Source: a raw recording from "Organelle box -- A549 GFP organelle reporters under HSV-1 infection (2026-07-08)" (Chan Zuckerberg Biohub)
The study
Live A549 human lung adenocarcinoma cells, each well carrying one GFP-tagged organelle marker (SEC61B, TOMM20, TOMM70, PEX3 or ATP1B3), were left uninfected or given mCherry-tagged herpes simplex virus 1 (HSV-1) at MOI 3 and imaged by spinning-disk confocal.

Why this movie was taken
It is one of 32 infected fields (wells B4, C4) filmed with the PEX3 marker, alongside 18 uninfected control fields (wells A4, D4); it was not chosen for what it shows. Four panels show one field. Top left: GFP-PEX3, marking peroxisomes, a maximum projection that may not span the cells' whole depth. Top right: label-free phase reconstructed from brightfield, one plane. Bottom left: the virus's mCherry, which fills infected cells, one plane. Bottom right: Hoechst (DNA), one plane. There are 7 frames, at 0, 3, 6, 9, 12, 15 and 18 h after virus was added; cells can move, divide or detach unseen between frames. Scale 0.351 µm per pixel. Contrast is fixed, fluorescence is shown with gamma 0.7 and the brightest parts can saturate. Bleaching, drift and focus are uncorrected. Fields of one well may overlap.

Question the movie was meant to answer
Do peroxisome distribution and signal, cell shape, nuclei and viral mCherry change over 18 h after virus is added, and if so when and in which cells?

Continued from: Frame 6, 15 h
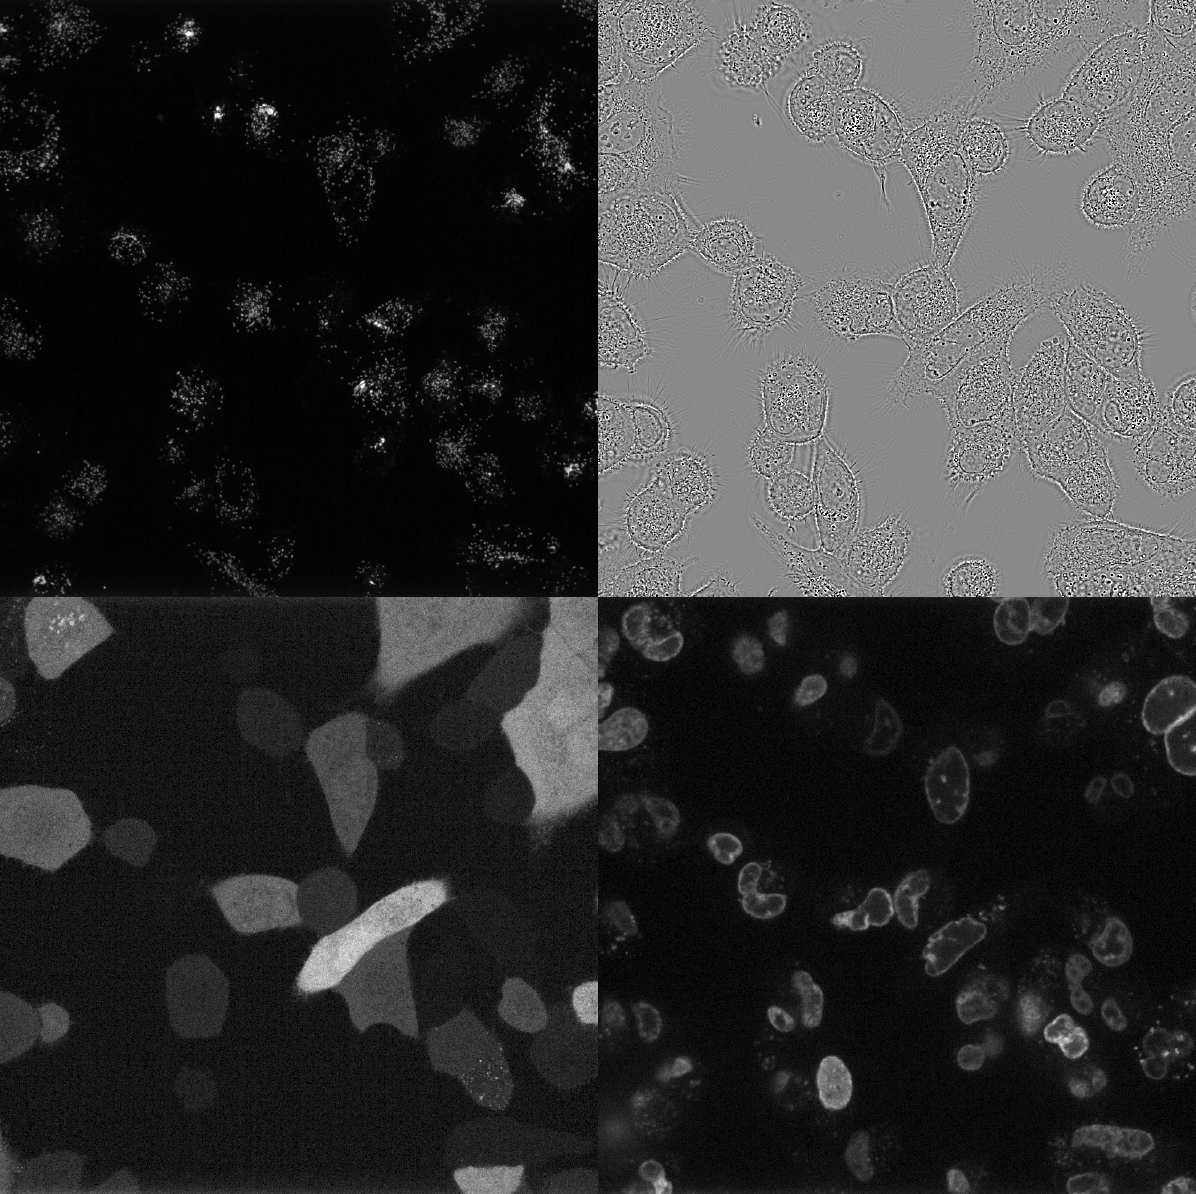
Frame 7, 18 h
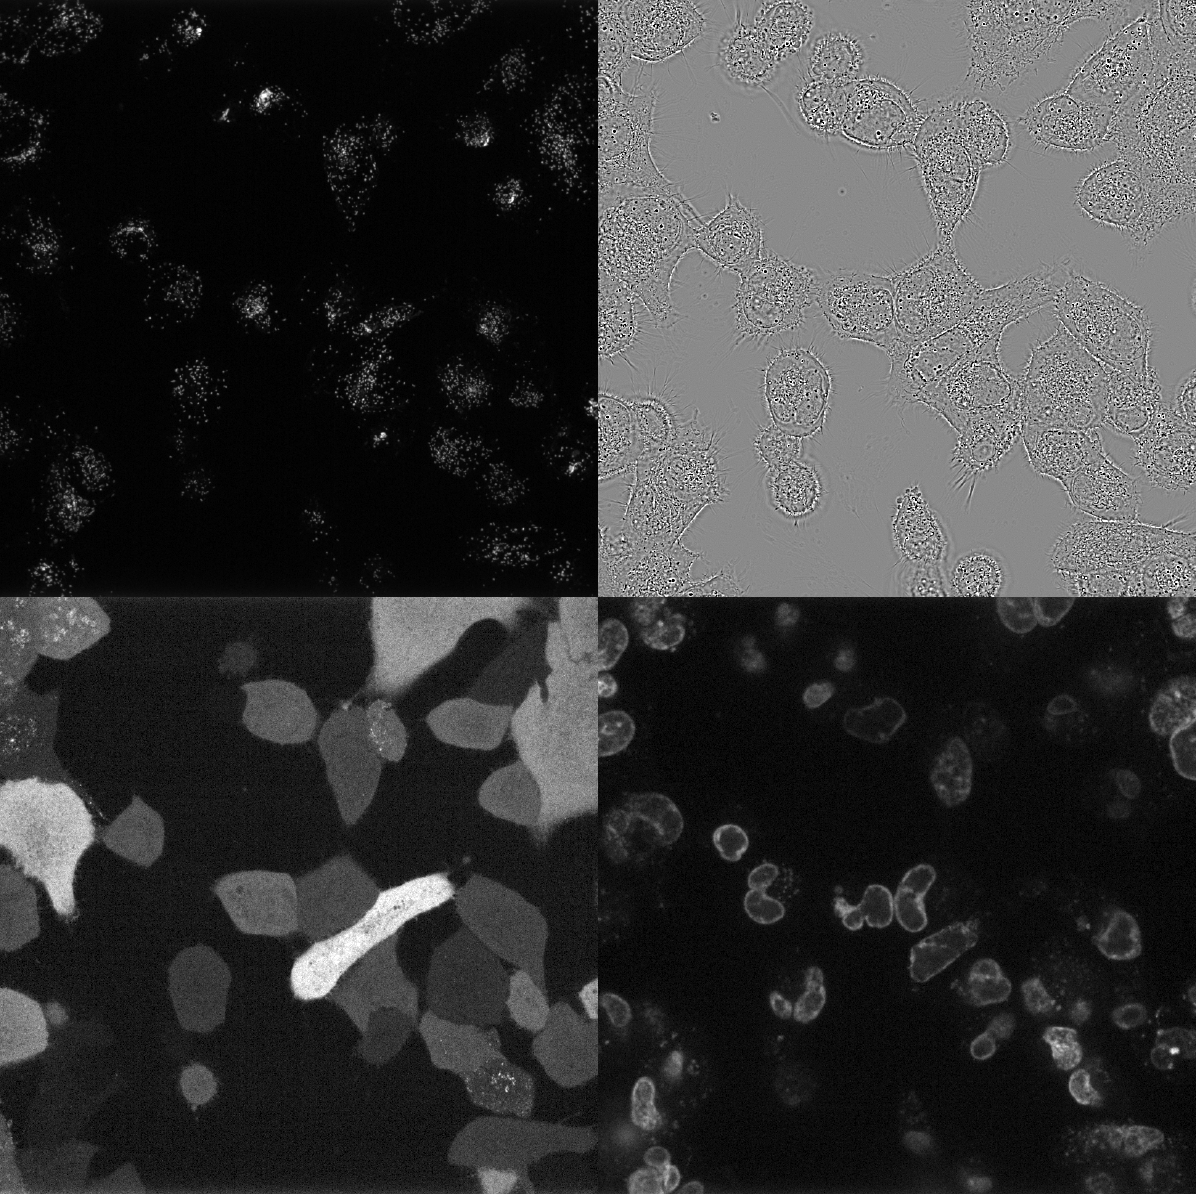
HSV-1 expression is now catching up in the slower cells. The large cell at the left has brightened most, about threefold, and many faint compact cells have strengthened as neighbours to their right become clearly positive. Early expressers, such as the former spindle cell and the right-hand sheet, have levelled off or dimmed. More positive cells now contain mCherry puncta, perhaps reporter in lysosomes or aggregates.

Contraction is partly reversible. The round cell beside the elongated one has flattened into an angular shape, its footprint up by more than half, and several positive cells around it have spread too. Rounding is therefore not a one-way endpoint here, and regained adhesion can accompany rising viral expression. The recovery is local: gaps still take almost a third of the field.

Chromatin rims stay widespread, sharpening in some small nuclei, but the upper-central nucleus and one in the right-hand sheet have become smaller in section and mottled; their contents may have reorganised, or focus shifted.

Peroxisomes have dispersed from a bright cluster in the right-hand sheet while gathering into an arc in a neighbouring compact cell, so no common layout emerges. The mCherry-negative cell with the textured nucleus has left its place after narrowing; migration, division or detachment could explain this.

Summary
HSV-1 delivers its genome to the nucleus, expresses genes in sequence and replicates there, reshaping host chromatin and the cell body. In this field, A549 cells still divided and spread at 0–3 h, with peroxisomes varying from tight perinuclear clusters to scattered rings. By 6 h some cells contracted and became granular, with at most a trace of reporter in one cell at the edge. mCherry was clear in about ten cells at 9 h, spread by 12 h, reached most cells by 15 h and was still rising in slower cells at 18 h while early expressers levelled off. Uneven entry or expression, or secondary spread, could explain the stagger. Chromatin moved to the nuclear rim from 9 h and rims were widespread by 15 h, probably because replication compartments filled the interior. PEX3 signal fell, most steeply from 9 to 12 h, while peroxisomes dispersed in some infected cells and clustered in others. Most cells were compact by 15 h, but several spread again by 18 h.

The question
Mostly yes, once compared with three uninfected fields. Viral mCherry is a trace at most at 6 h, clear at 9 h, and at very different levels in most cells at 15 and 18 h. Nuclei change from textured chromatin to rims around dark interiors at 9–18 h, including in weakly positive cells; such nuclei are rare in controls. Open area rises from about 5% at 3 h to 32% at 18 h, whereas control gaps close completely or nearly so, so contraction is associated with infection. Total PEX3 signal halves and bright clusters drop from about 30 to 8; control totals hold or rise and their clusters change little. Two other infected fields behave alike. Bleaching alone is therefore not the cause, but rounding and limited projection depth leave true PEX3 amount and peroxisome number open. Peroxisome layout changes cell by cell, with no shared viral pattern.

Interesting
First, reporter level and chromatin remodelling are poorly coupled: a faintly positive cell at the left already has a sharp rim at 12 h. Reporter may lag replication, or host shutoff may limit it. I am fairly confident of the mismatch, less so of the cause. ICP4 and ICP8 staining, with a polymerase inhibitor, would test it.

Second, contraction appears before visible mCherry and partly reverses: a round central cell at 15 h is spread at 18 h. Adhesion may be lost and regained as infection proceeds. The reversal is clear, and the controls make a viral cause of the contraction likely. Faster imaging with a focal-adhesion marker, in infected and control wells, would test it.

Third, one cell near the lower centre kept a textured nucleus ringed by peroxisomes, without detectable mCherry, until 15 h, though by then it had narrowed and its ring had thinned. It may have restricted or delayed infection; some cells are abortively infected and mount the antiviral response (PMC6570482). Confidence is low, since it left its place by 18 h. Longer tracking, then viral DNA FISH and interferon-response staining, could separate these.

